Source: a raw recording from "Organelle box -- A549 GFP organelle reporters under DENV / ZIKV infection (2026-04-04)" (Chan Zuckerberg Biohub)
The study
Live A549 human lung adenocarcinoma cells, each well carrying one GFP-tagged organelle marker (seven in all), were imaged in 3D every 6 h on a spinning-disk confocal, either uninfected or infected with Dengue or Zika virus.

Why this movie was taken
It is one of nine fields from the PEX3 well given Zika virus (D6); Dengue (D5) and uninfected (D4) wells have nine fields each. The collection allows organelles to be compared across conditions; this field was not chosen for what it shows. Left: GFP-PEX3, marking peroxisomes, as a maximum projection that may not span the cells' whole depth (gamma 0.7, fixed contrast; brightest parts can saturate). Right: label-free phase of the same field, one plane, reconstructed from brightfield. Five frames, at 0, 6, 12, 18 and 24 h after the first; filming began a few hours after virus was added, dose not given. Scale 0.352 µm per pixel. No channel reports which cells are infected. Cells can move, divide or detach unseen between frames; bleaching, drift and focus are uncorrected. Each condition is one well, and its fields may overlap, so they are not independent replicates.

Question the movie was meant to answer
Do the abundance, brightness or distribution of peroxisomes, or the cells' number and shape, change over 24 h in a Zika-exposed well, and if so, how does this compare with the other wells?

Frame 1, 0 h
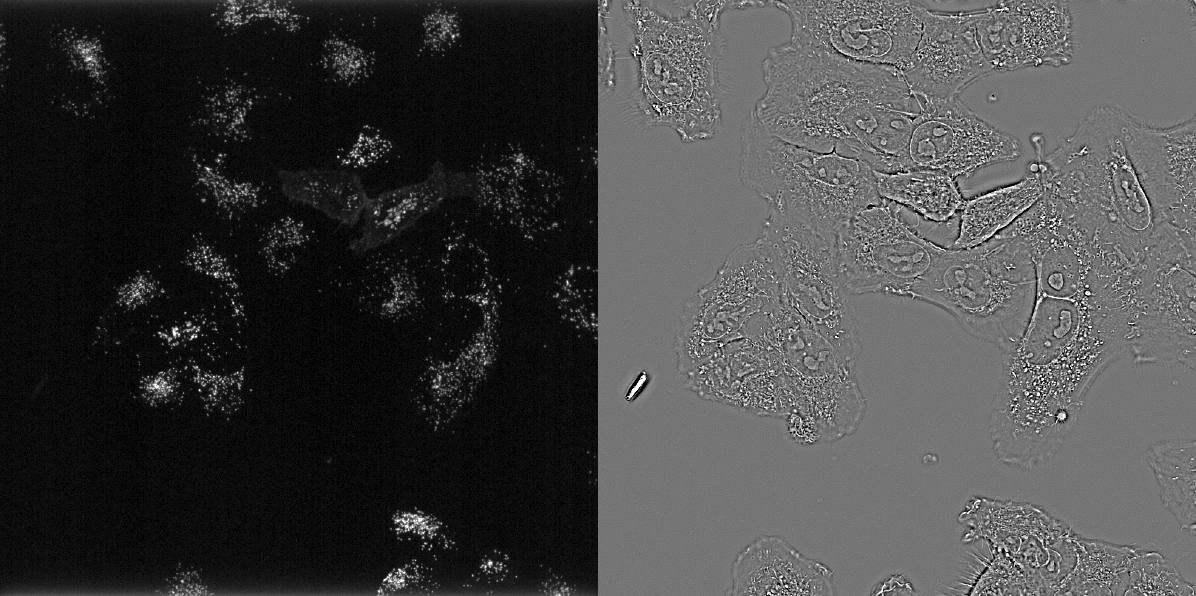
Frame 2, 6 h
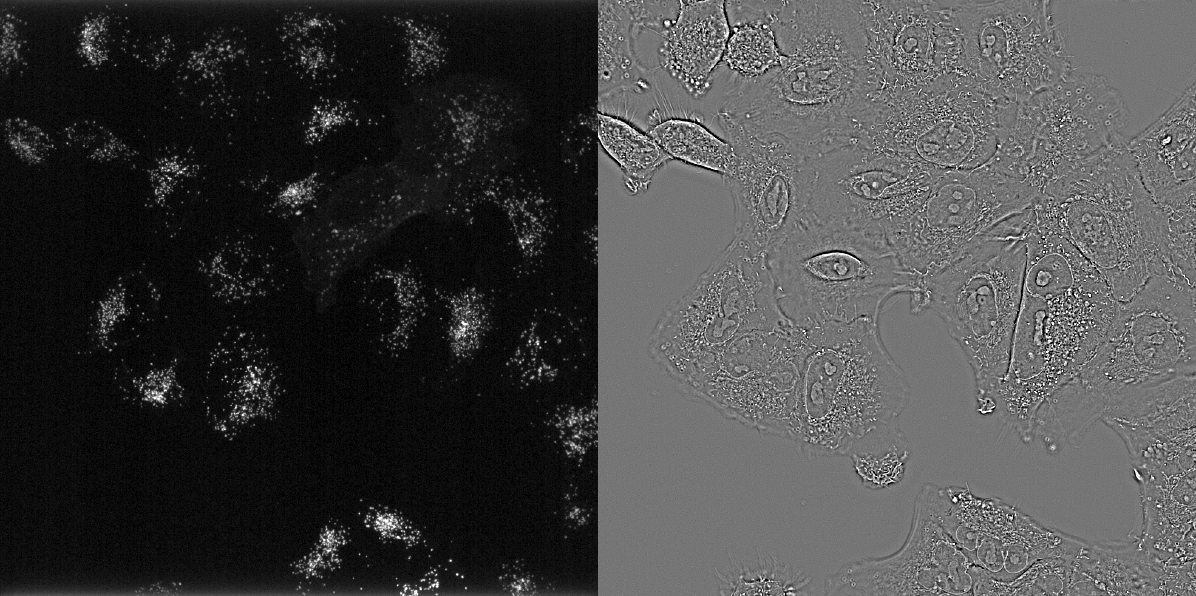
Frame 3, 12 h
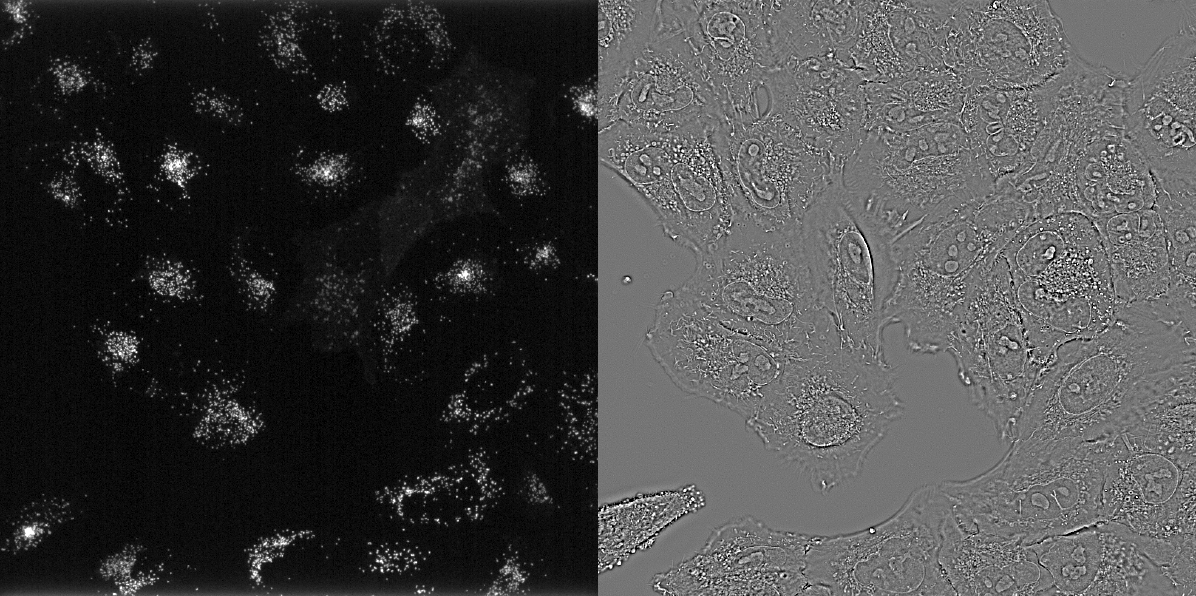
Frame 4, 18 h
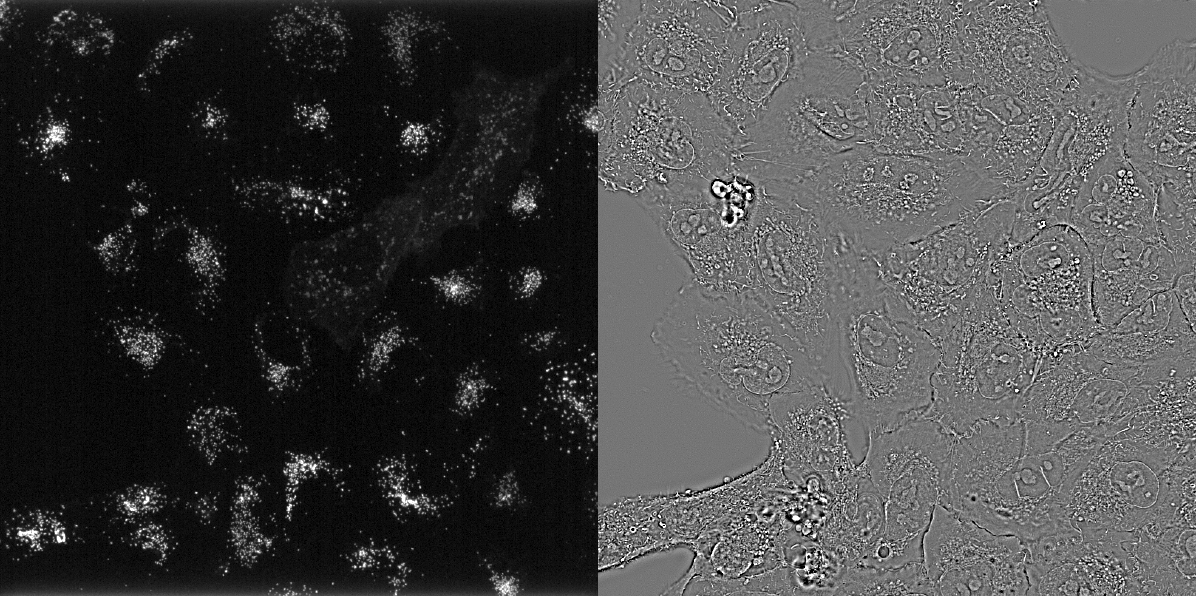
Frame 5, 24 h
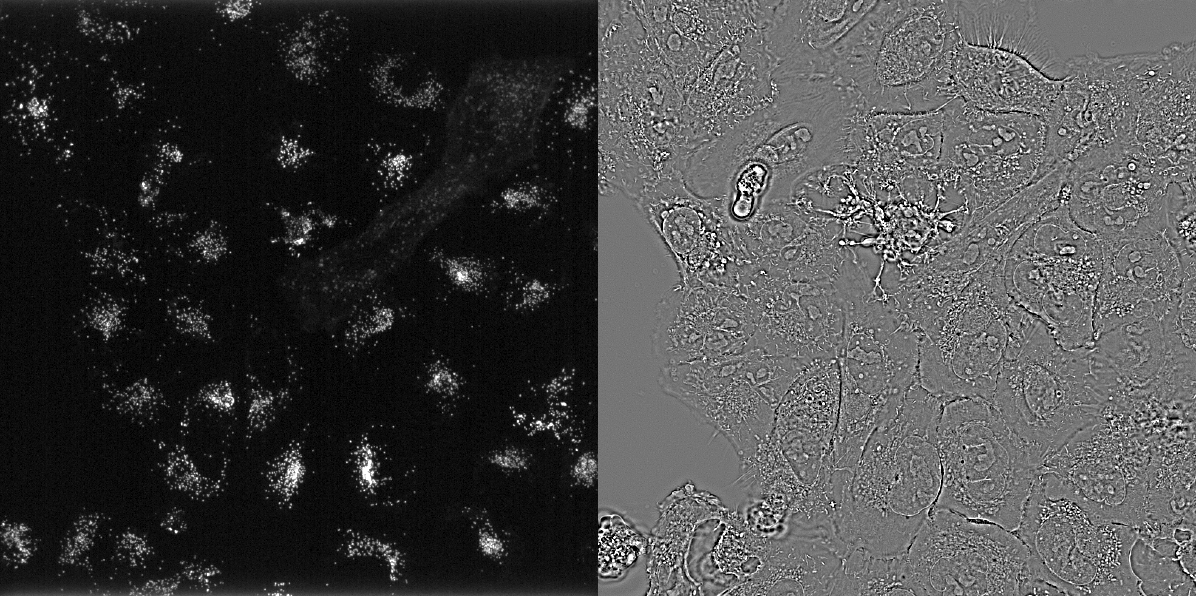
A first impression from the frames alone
Enlarged PEX3 bodies may precede cell collapse. Frames: at 18 h a flat, broad cell has a spread line of unusually large bright puncta; at 24 h a shrunken body with branched processes and compact PEX3 patches lies in about that position. Inference: peroxisome swelling, clustering or autolysosomal uptake may mark stress hours before shape changes. Chunky PEX3 in the lower-left cell before its disappearance, and coarse clumps in another Zika field at 24 h, support a recurring association. The order rests on one probable cell identity.

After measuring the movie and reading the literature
Bright peroxisome spots before one cell's collapse
One flat cell in a Zika-exposed well showed a patch of unusually bright peroxisome spots and had probably collapsed into a branched body six hours later, but in the same test 14 of 18 bright-spot cells looked intact at the next frame and collapse was not clearly commoner than in cells without such spots.

Said first: the test that the claim needs, whether bright-spot cells collapse more often than matched neighbours, gave no clear answer. In three Zika fields between 18 and 24 h, 4 of 18 cells with most bright spots became abnormal, against 2 of 18 with fewest (p = 0.66); without the prompting cell, 3 of 17 against 2 of 18. The direction favours the idea and the numbers cannot exclude a modest effect. Masking was incomplete: I recognised several cells, including the prompting one, and two of the high-group cells (19, 20) were abnormal only mildly, one already at 18 h. Identity across each 6 h gap is by position.

What is seen is one cell. At 18 h it carries a band of peroxisomes with bright bodies at one end; at 24 h a branched, beaded remnant lies about 30 pixels below. The shift of two neighbours makes it probably the same cell. At the bright end 8 of 28 spots passed an intensity reached by 9% of spots in the field, and 0 of 21 at the other end; the cut was made after looking, and a rank test gave p = 0.11. Widths are ordinary, so brightness is shown and swelling is not. Similar patches occur in uninfected fields, and the cell was as bright 18 h before collapse.

Measurements on each side. Against a warning sign: 14 of 18 bright-spot cells looked intact at 24 h; abnormal bodies in the Dengue field and in Zika 5 and 3 followed ordinary spots (2-7%). For it: the direction of the comparison; a Zika 5 cell with 28-36% bright spots that became abnormal; and the lower-left cell cited by the reader, which had the joint highest count of large bodies and may have rounded up, although attached cells also occupy that corner at 24 h.

Imaging could contribute. Maximum projection stacks peroxisomes lying at different depths, spots are near pixel size after reduction, and bright pixels clip; so overlap or thickness could make "large" bodies. It would not make the branched body, which is in the phase image. Focus and bleaching are uncorrected.

Mechanism is untested: no lysosome, death or viral reporter is in these cells. At 18-24 h large bodies were commoner in exposed wells (43/269 Zika, 14/98 Dengue, 7/208 uninfected cell-frames), but with one well each this may be a well effect, and Gaussian fits show it weakly.

There is no paper for the dataset. The nearest that I opened, PMC6678468, reports fewer peroxisomes after Zika infection. What remains new is one ordered, probable case; whether it is more than coincidence cannot be told here.

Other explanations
1. Peroxisome clustering, swelling or lysosomal uptake as an early sign in some cells: about 15%. For: one event; 4 against 2 of 18. Against: no significant difference, no steady build-up, ordinary widths; lysosomal uptake untested because there is no LAMP1 in the same cell. 2. A change linked to exposure rather than to collapse: about 20%. For: at 18-24 h, cell-frames with at least 2 large bodies were 43/269 (three Zika fields), 14/98 (one Dengue), 7/208 (two uninfected). Against: one well each, fields may overlap, the same cells count at 18 and 24 h, thresholds depend on crowding, and Gaussian fits show only a weak difference. 3. Mistaken identity, the body having come from elsewhere: about 10%; the matching local shift argues against it.

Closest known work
Nearest opened: PMC6678468 (passages): ZIKV depletes peroxisomes in human astrocytes and U251 cells; it concerns number, counts only structures of 0.001-0.05 cubic µm, and the passages read do not link body size to death. PMC8874546 (opened, passages): ZIKV capsid lowers peroxisome abundance in A549; same cell type, no death timing in the passages read. PMC7349056 (opened, passages): ZIKV-infected A549 cells shrink and bleb at 4 days; apoptosis is mainly in RIG-I knock-outs; no peroxisomes in the passages read. Not opened: PMC12238565 (high Pex3 gives peroxisome clusters in yeast, relevant as the reporter is PEX3), PMC8147788 (pexophagy review), PMC9366835 (cytomegalovirus and organelle contacts), PMC5539279 (rotenone alters peroxisome form). Left as new: only the order bright spots, then collapse, in a single probable cell.

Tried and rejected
Per-cell top-spot intensity: depends on crowding. 3x3-opening detector: misses most of the visible case, so it is used only as a second measure. Automatic phase-texture finder: median texture rose from 14 to 33 and it flagged living cells. Forward galleries of checks (22-23 of 24 and 11 of 13 intact by eye, unblinded): rejected as the main test because they mix wells and times with few deaths and some cells appear twice; replaced by checks. Backward check: sites picked by eye, with mostly ordinary spots beforehand, though Zika 5 #8 had 28% bright spots, main field #1 (lower left) had 5 large bodies and #2 coarse spots. Whole-frame registration: inconsistent.

